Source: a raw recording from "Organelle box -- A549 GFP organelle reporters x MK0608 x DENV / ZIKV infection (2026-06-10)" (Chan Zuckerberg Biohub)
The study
Live A549 human lung adenocarcinoma cells carry one GFP organelle marker and one mCherry virus reporter. Wells combine dengue, Zika or no infection with MK-0608, an inhibitor of viral genome replication, or its solvent DMSO.

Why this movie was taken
It is one of 16 fields of well C1, dengue virus with DMSO (vehicle). Uninfected and MK-0608 wells were filmed with the same marker for comparison. Top left: GFP-SEC61B, an endoplasmic reticulum marker, as a maximum projection that may not span the whole cell depth. Top right: label-free phase, one plane. Bottom left: mCherry pAL40, a dengue infection sensor; from general knowledge, not the record, such sensors are anchored in the endoplasmic reticulum and enter the nucleus once cut by viral protease. Bottom right: merge, GFP green, mCherry magenta. Spinning-disk confocal, 0.352 µm per pixel, fluorescence at gamma 0.7; bright parts can saturate. Four frames, at 0, 6, 12 and 18 h after the first; filming began a few hours after virus was added, dose not given. Cells can move, divide or detach unseen between frames. No correction for bleaching, drift or focus. Nobody chose this field for what it shows.

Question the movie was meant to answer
Do the endoplasmic reticulum marker, the virus sensor and the cells' appearance change over 18 h in the dengue well, and if so, when and in which cells?

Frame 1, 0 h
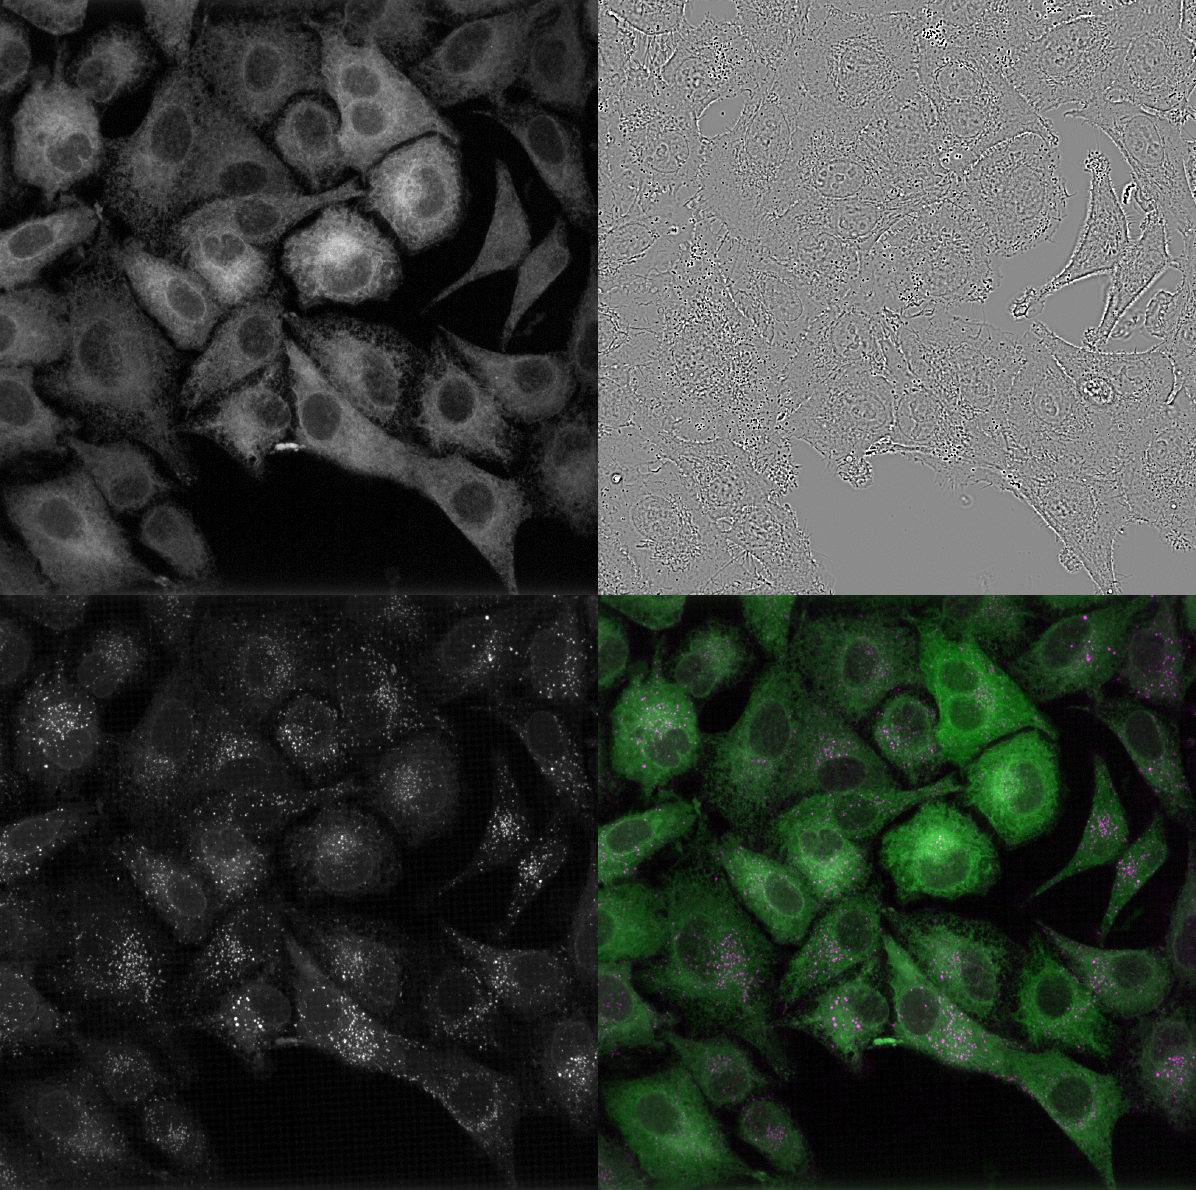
The endoplasmic reticulum is the organelle at stake in these A549 cells. Its membrane is continuous with the nuclear envelope, and SEC61B belongs to the channel through which new proteins enter it. In other work, dengue translates its polyprotein there, cuts it partly with its NS2B-NS3 protease, and folds the membrane into vesicles where its RNA is copied. The sensor should therefore stay on the reticulum until protease frees mCherry to enter the nucleus, so the experiment asks whether reticulum and sensor change together, and in which cells.

At this first time point, no cell shows a clear sign of infection. SEC61B fills the cytoplasm, resolves into a lacy network at thin cell margins, and rims dark nuclei. A few cells have a brighter, denser reticulum beside the nucleus, but uneven marker expression or greater cell thickness could explain that. The sensor is dim in the cytoplasm, with many puncta clustered near nuclei, and no nucleus stands out above its cytoplasm. The puncta are probably lysosomes holding acid-resistant mCherry, though this is a guess. Most cells are flat and attached, in an incomplete sheet with open gaps. Virus may already be inside some cells, with too little protease yet to register.

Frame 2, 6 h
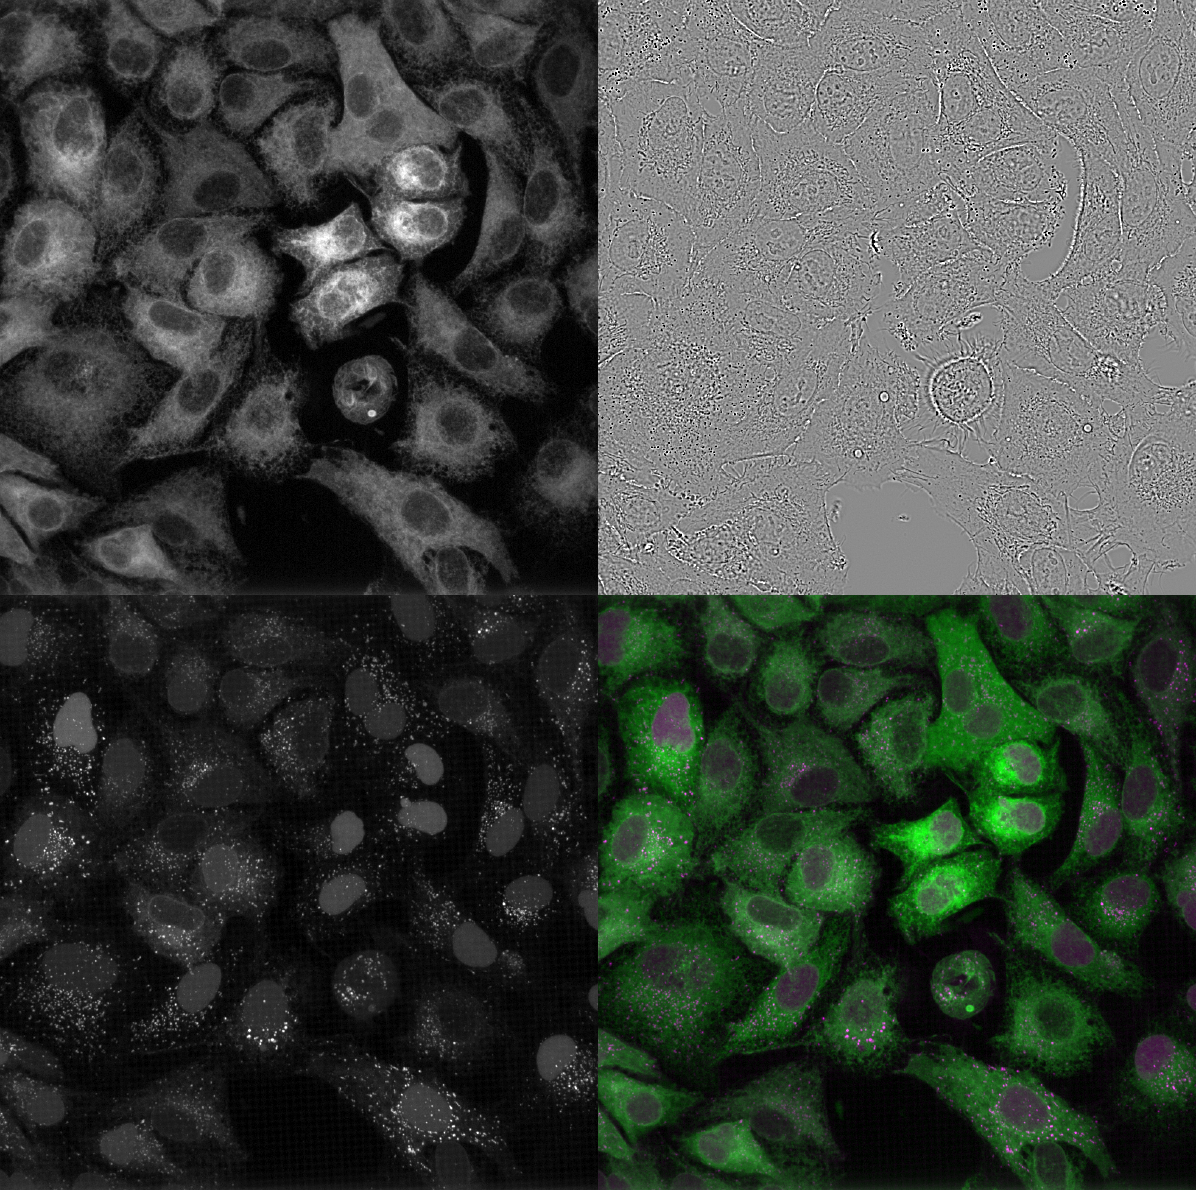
Viral protease is now probably active in many cells: the sensor's mCherry has moved into their nuclei, as expected once it is cut from the reticulum. The response is uneven. Some nuclei stand well above their cytoplasm, many are modestly filled, and a few remain dark, perhaps reflecting different virus doses or entry times, or simply sensor levels. Puncta persist beside filled nuclei, so they seem to be a separate pool.

The reticulum lags or varies. Four compact cells with filled nuclei have intense, dense SEC61B beside the nucleus, which could be membrane gathering for replication. However, they lie where two bright cells sat earlier and are probably their daughters, so inherited marker and smaller, thicker shape may contribute. The large binucleate cell has mCherry in both nuclei but an even reticulum, so cleavage does not require visible remodelling.

One rounded cell, tethered by retraction fibres, is probably in mitosis; without an intact nuclear envelope, its sensor cannot be read.

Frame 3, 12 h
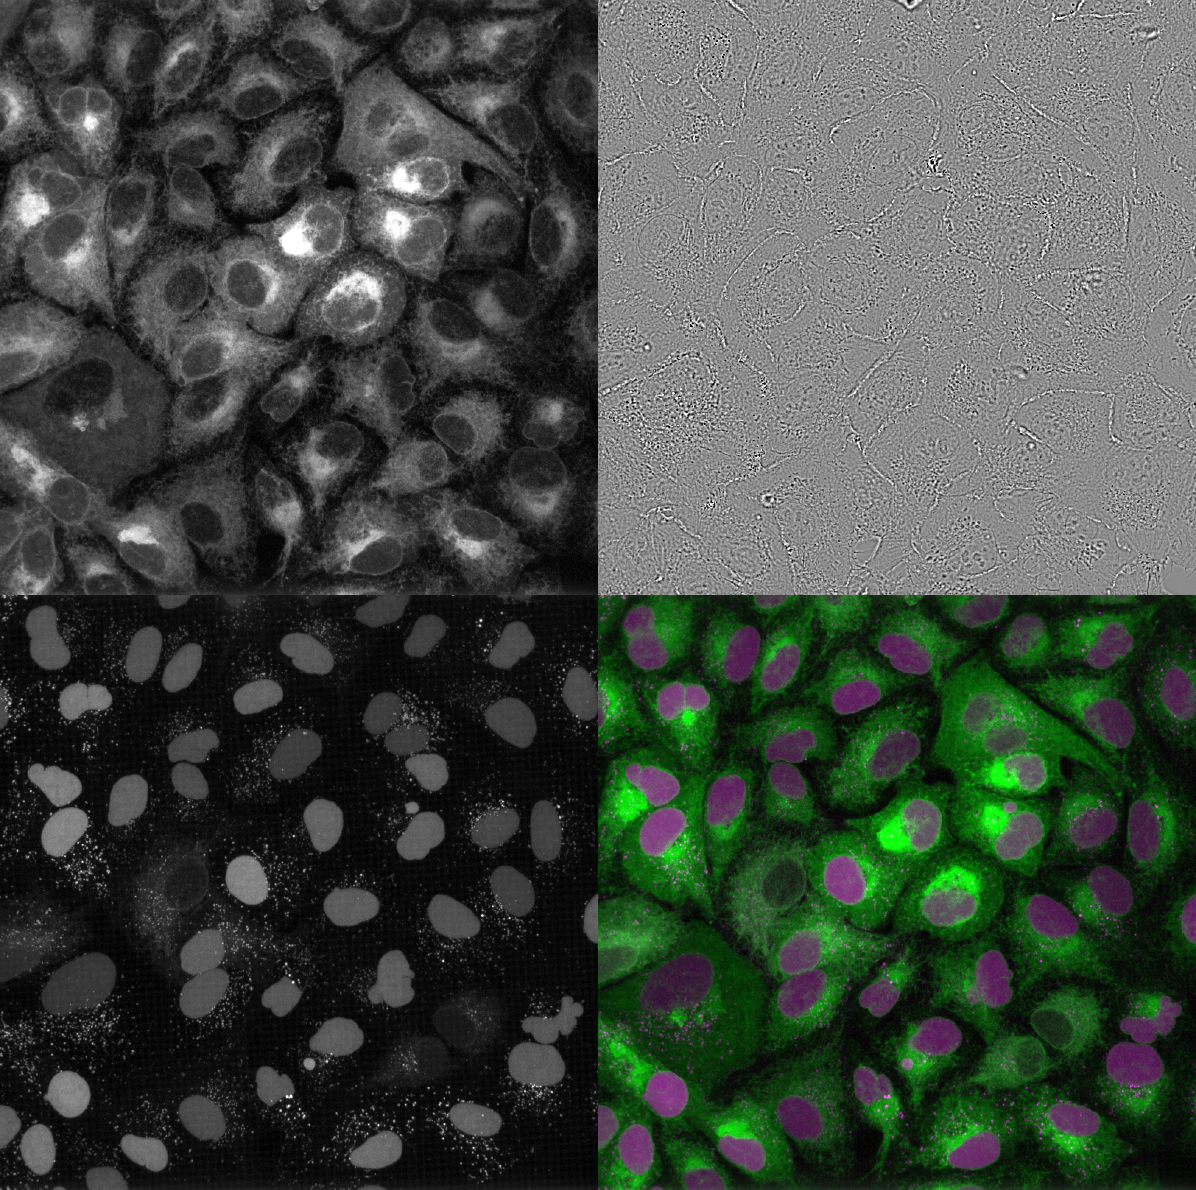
Dengue protease activity has now spread to nearly the whole sheet, and the endoplasmic reticulum is reorganising with it. mCherry fills most nuclei, generally more strongly than at 6 h. In many of these cells SEC61B has gathered into a dense mass on one side of the nucleus, probably membrane drawn together around replication sites; in other work flaviviruses converge reticulum clusters into such perinuclear compartments (PMC10754076). The masses now also occur well away from the four compact bright cells, so inherited marker or cell shape alone no longer explains them.

Three cells keep sensor in the cytoplasm and dark nuclei, and their reticulum is still fairly even, which ties remodelling to cleavage. The binucleate cell, with only modest nuclear mCherry, also lacks a mass, so remodelling probably follows cleavage. The largest cell, modestly filled too, has lost the lacy network seen at 6 h: its SEC61B is smooth, with a few small clumps beside the nucleus.

Several nuclei are notched or lobed, some against a mass, but such nuclei are common in uninfected wells of this line, so they are not a sign of infection by themselves. The cells have closed most gaps and remain attached, with no obvious death. The rounded cell's fate cannot be traced.

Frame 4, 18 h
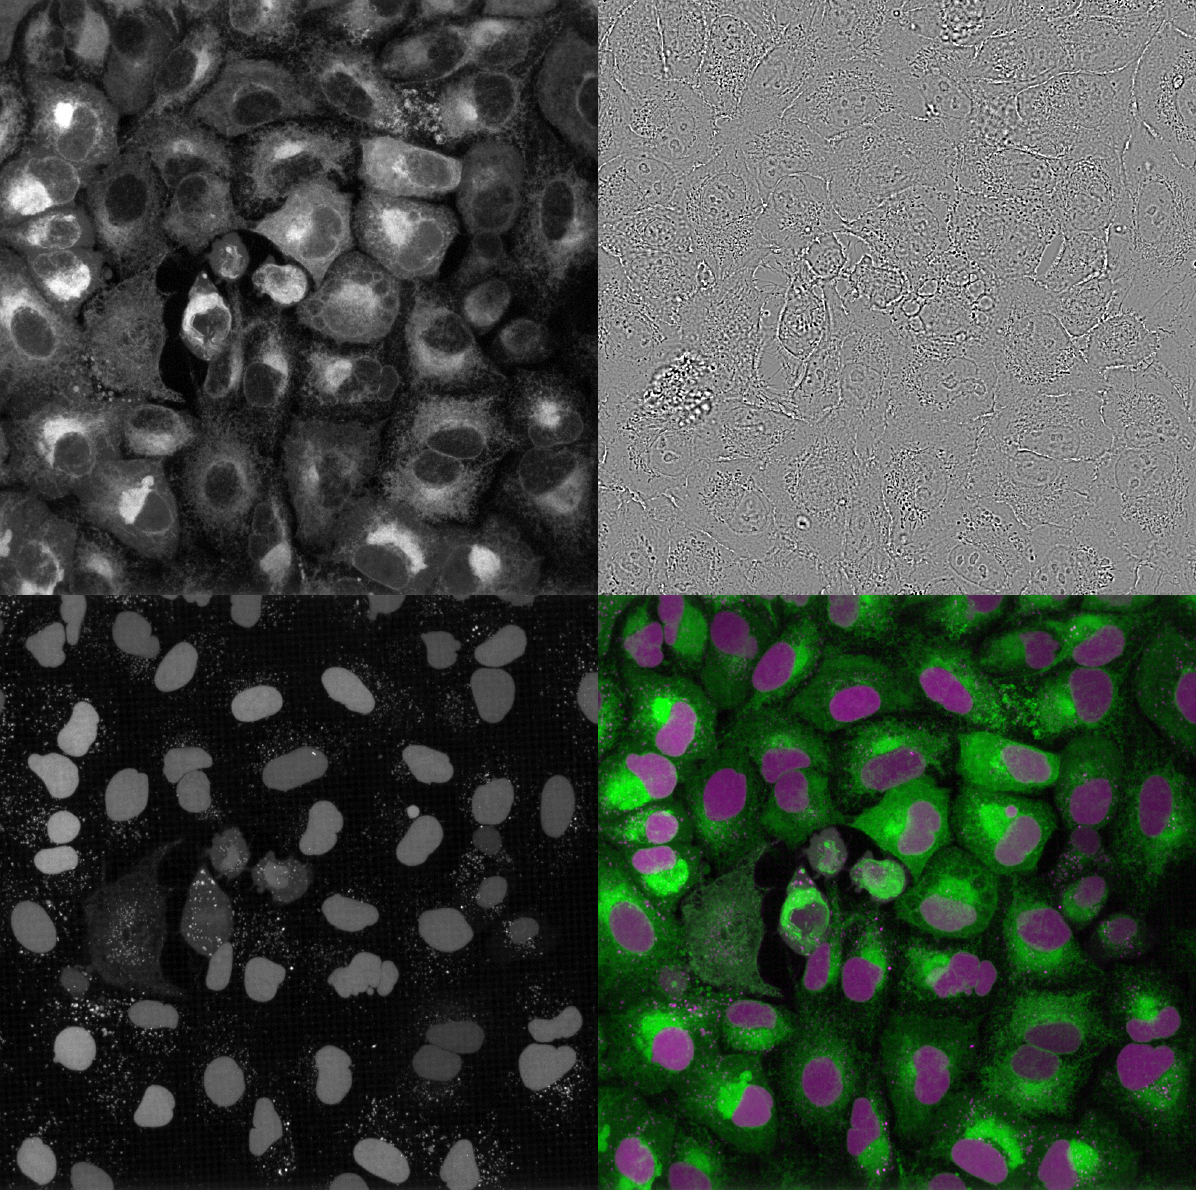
Infected cells are now beginning to die while endoplasmic reticulum remodelling continues in the survivors. Three neighbouring cells have shrunk and pulled away, opening a gap. Two are small and ragged, with mCherry spread through their bodies at about half the level of a brighter centre, which suggests partly leaky nuclei. The third is spindle-shaped, with even sensor throughout and dense SEC61B around a dark centre; it may be dying too, but mitosis could look the same. A nearby cell keeps its nuclear mCherry but has rounded reticulum-rimmed bulges at its edge, either blebs or vacuoles.

Blistered remains lie where the binucleate cell and the largest cell stood. Both binucleate nuclei are gone, and only a small dim mCherry body lies where the largest cell's nucleus was, so both probably died; neither had shown a large dense mass, so death may not require one. A third patch of remains lies at the field edge. Uninfected and MK-0608 fields examined show no such remains at this time, which makes dengue the likely cause, though the events are few.

Two adjacent cells with dark nuclei at 12 h now have modest nuclear mCherry and only slightly denser reticulum beside the nucleus, supporting cleavage before remodelling. Elsewhere more SEC61B masses are compact and sharply bounded. One flat cell, probably the third late cell, still has diffuse sensor and an even network, but its nucleus cannot be made out.

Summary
Dengue depends on the endoplasmic reticulum of its host cell. In other work, its polyprotein is made and cut at that membrane, which the virus then remodels to copy its RNA. Here the sensor reports protease activity and SEC61B shows the membrane's response. At 0 h the reticulum formed an even network and no nucleus stood out in the sensor. By 6 h mCherry had entered many nuclei, unevenly from cell to cell, while the reticulum was dense mainly in four compact, probably daughter, cells. By 12 h most nuclei were filled, and many cells had drawn SEC61B into a mass beside the nucleus, probably around replication sites. By 18 h many masses were compact and sharply bounded, and two late cells had gained modest nuclear mCherry with little remodelling. Three cells had shrunk: in two, sensor had spread around a still brighter centre, as partly leaky nuclei would allow; the third may be dying or in mitosis. Two large cells had been replaced by blistered remains. Most cells stayed attached.

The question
Yes: all three readouts change. The sensor changes first, in many cells at 6 h and nearly all by 12 h. The reticulum follows: very dense SEC61B masses number about 1, 3, 9 and 13 at the four times, in cells with filled nuclei, whereas cells with dark nuclei at 12 h keep an even network. Phase shows gaps closing by 12 h, then shrunken cells and remains at 18 h. A second field of this well changes the same way (0, 3, 18 and 18 masses). Two uninfected fields, one with MK-0608, show neither nuclear filling nor sharply bounded masses, only a few uniformly bright cells, so both changes belong to infection. Two dengue fields with MK-0608 separate them: nuclei fill later and less completely, with many filled by 18 h, yet compact masses are nearly absent (0 to 4 bright patches). Large masses therefore seem to need genome replication, or the viral protein it yields, more than cleavage does. In other work a similar sensor also began to enter nuclei about 8 h after dengue infection, and not in mock cells (PMC9640912). Each condition is one well, and six-hour gaps make single-cell tracking uncertain.

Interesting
1. With MK-0608, many dengue cells show nuclear mCherry but almost no compact SEC61B mass. Protease translated from incoming genomes may suffice to cut the sensor, or the drug may only slow replication. In other work Zika replication compartments can form without polymerase activity when viral proteins are supplied (PMC10754076), so scarce viral protein could explain the missing masses. Confidence is moderate; measuring viral RNA and NS3 in the same cells, across doses, would separate these.

2. The binucleate cell and the largest cell had modest nuclear mCherry and no large dense mass at 12 h, yet only remains lay there at 18 h. Large or polyploid cells may dilute viral products, or die by another route. With two cells, confidence is low. Tracking cell size, sensor and a death dye across all 16 fields would test it.

3. Sensor puncta, often clustered beside nuclei at 0 h, are more scattered by 18 h. The brightest puncta dim in uninfected wells too, so dimming is not a virus effect; bleaching is possible. Scattering increased in the dengue fields, with or without MK-0608, but not in the uninfected ones. Lysosomes may disperse after infection. Confidence is low; a lysosome dye would help. Notched nuclei, by contrast, are common without virus.

